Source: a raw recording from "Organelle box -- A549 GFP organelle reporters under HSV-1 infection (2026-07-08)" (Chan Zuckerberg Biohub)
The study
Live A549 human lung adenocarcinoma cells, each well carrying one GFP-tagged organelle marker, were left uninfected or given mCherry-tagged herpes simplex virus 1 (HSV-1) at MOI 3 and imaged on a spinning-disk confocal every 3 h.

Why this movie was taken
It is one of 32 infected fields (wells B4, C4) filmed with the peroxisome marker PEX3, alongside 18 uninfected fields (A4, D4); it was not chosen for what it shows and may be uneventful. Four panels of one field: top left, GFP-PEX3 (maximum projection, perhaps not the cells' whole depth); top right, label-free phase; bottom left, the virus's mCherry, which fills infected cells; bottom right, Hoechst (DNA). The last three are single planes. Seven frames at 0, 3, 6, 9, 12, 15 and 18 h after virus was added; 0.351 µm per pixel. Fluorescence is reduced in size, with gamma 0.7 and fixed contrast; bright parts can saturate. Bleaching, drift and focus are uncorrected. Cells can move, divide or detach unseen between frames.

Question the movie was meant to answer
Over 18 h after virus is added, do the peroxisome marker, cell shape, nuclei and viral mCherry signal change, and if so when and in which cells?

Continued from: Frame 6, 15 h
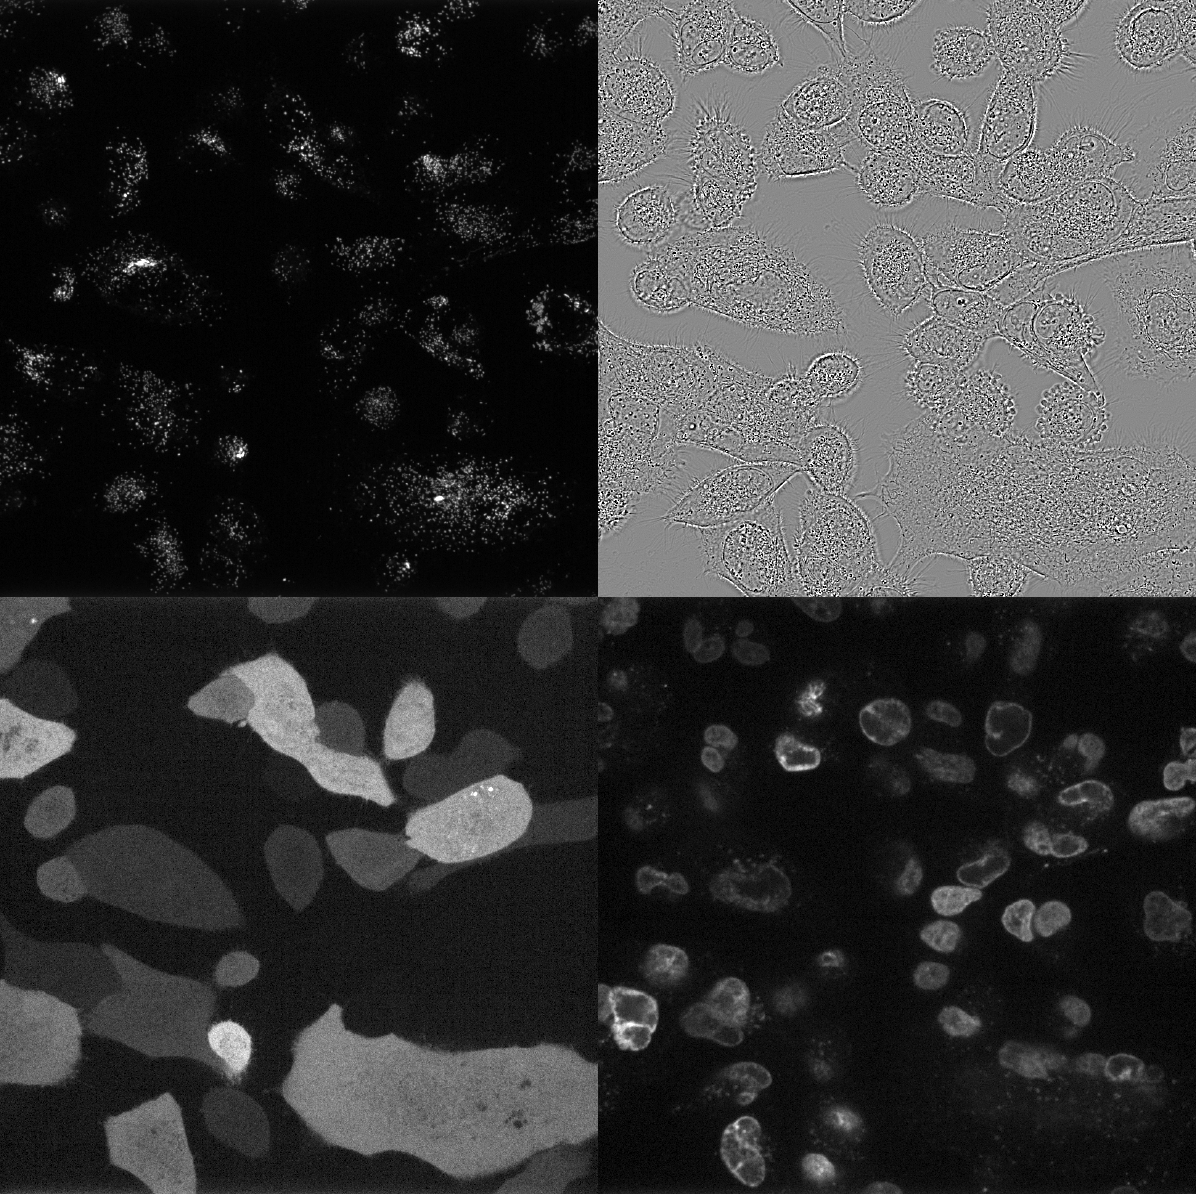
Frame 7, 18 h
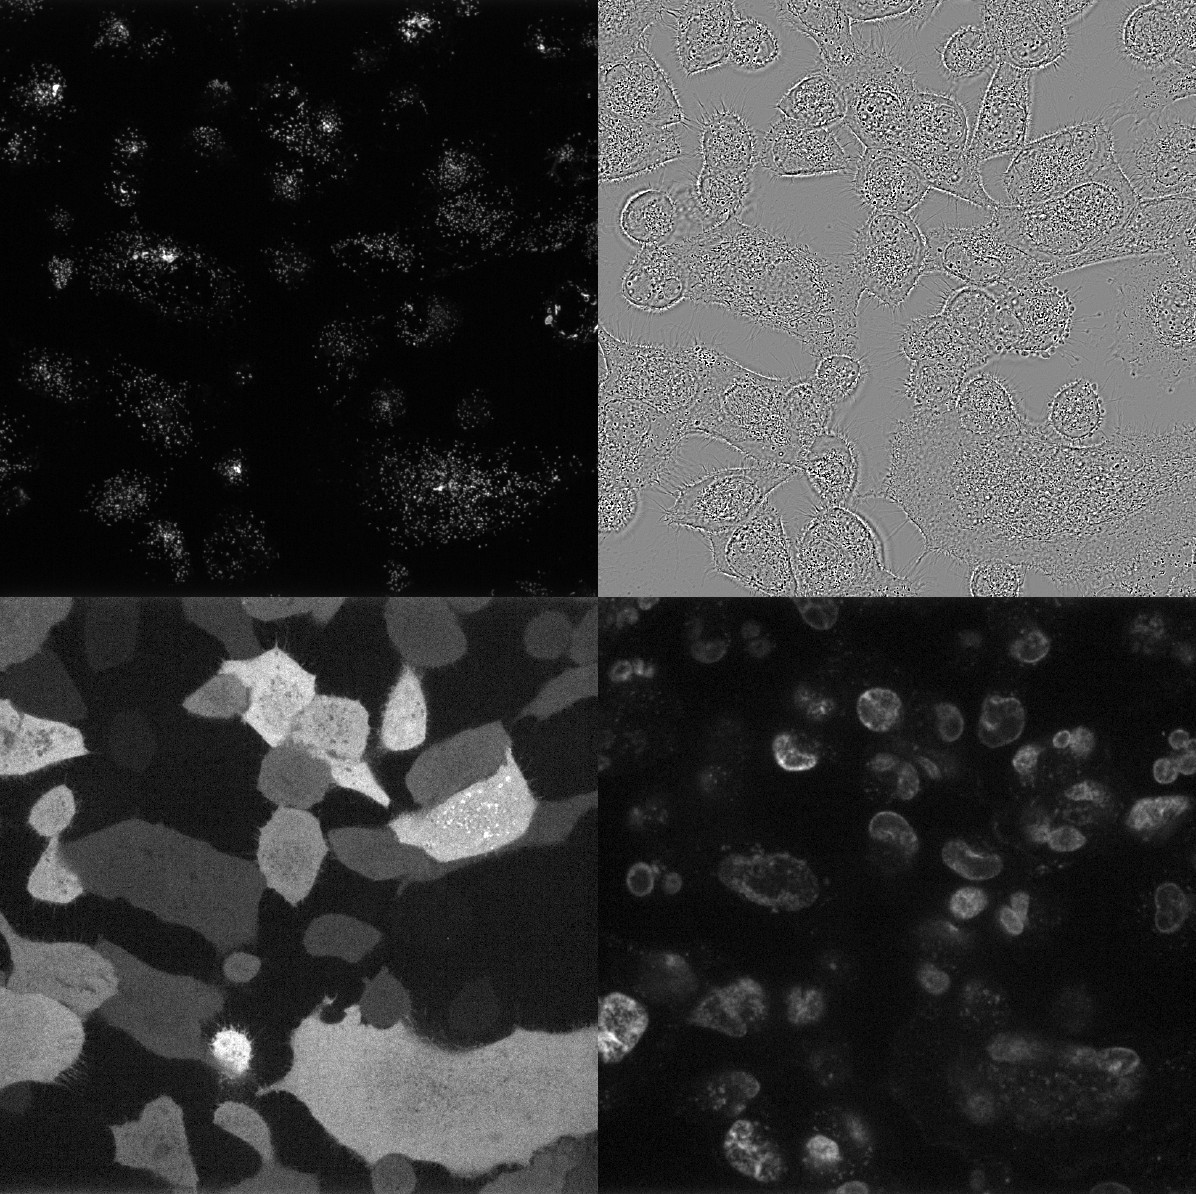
Viral expression is still spreading in a staggered way: mCherry has brightened sharply in several dim cells, including one beside the brightest elongated cell. It has also appeared faintly in part of the group right of centre that was dark at 15 h. Sharp intensity steps persist between most neighbours, so fusion is not general.

Strongly positive cells now have spiky retraction edges and dark, vacuole-like spaces. One right-of-centre cell has gone from a few mCherry puncta to dozens, probably cytoplasm taken up into lysosomes, where mCherry resists acid and degradation, though reporter aggregation is possible.

Some hollow nuclei at the left now look mottled throughout, perhaps as replication compartments reshape chromatin, but focal plane could contribute.

Peroxisomes do not multiply visibly, and GFP-PEX3 across the field is now about half its starting level, a loss that uninfected fields do not show. In the left-of-centre cell the juxtanuclear band has split into one large and two small bright clumps that remain beside the nucleus, so clustering there persists; the giant cell's intense focus has shrunk further. The mCherry-dark right-edge cell still has enlarged bodies, now fewer and partly ring-like.

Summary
HSV-1 delivers its genome to the nucleus, where staged gene expression and DNA replication redirect the cell; peroxisomes supply lipid and redox functions and, in other work, antiviral signalling (PMC5320731). At 0–3 h these A549 cells were spread, motile and cycling, closed most of a bare strip, and had separate, mostly juxtanuclear peroxisomes. Some cells contracted at 6 h, before any mCherry was visible. Viral mCherry first appeared at 9 h in about seven cells, reached about twenty by 12 h and most cells by 15–18 h, at very unequal levels. The monolayer broke up over the same period, leaving retraction fibres and wide gaps. A giant multinucleate cell, probably a product of fusion, was present by 12 h. Hollow, bright-rimmed nuclei, first suspected at 9 h, were widespread by 15 h, and some were mottled at 18 h, probably because viral replication compartments displaced chromatin, as in other work (PMC6832731). Peroxisomes stayed punctate in most cells without visibly multiplying, while total GFP-PEX3 signal fell by about half.

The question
This movie answers it largely, with uninfected fields for comparison. Viral mCherry clearly changes: absent through 6 h, faint at 9 h, widespread by 15 h. Cell shape changes from 9 h, including in cells still mCherry-dark, while three uninfected fields closed their gaps and kept dividing; contraction at 6 h is not distinctive. Nuclei change convincingly by 15 h in many cells, and uninfected nuclei stayed evenly textured. No clear mitotic figure was seen here after 0 h, though one field gives small numbers. GFP-PEX3 dims mainly after 6 h in this and two other infected fields, but its total is nearly steady in uninfected ones, so bleaching alone is not the cause. Protein loss, cell retraction and peroxisomes outside the imaged depth remain possible, and mCherry-dim areas were not spared. Hoechst also fell in uninfected fields, but less. Peroxisome arrangement changes only in individual cells, with no consistent clustering or dispersal linked to infection.

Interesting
1. The giant cell's peroxisome clusters gave way to scattered puncta around one intense focus, which then shrank (12–18 h), while an unfused-looking cell kept tight juxtanuclear clumps. Fused cells may be merging their microtubule-organising centres. Fusion is likely, the mechanism a guess. Test with frequent imaging of tubulin and centrosomes, with gB-null virus or nocodazole.

2. A right-edge cell, mCherry-dark throughout, held enlarged peroxisomal bodies from 12 h, striped masses at 15 h and partly ring-like ones at 18 h. This could be impaired fission, PEX3-driven membrane growth with pexophagy, or early infection without reporter; in other work ER contacts through ACBD5 balance peroxisome proliferation against membrane expansion during infection (PMC9366835). I am confident of the unusual shape, not its cause. Test with PMP70, catalase, LC3 and ICP4 staining, and uninfected controls.

3. One strongly positive cell went from a few mCherry puncta to dozens between 15 and 18 h; other infected fields show similar puncta in some cells. Lysosomal uptake of cytoplasm is plausible, with reporter aggregation an alternative; confidence is moderate to low. Test with LAMP1 co-imaging, autophagy-deficient cells and a less acid-resistant reporter.

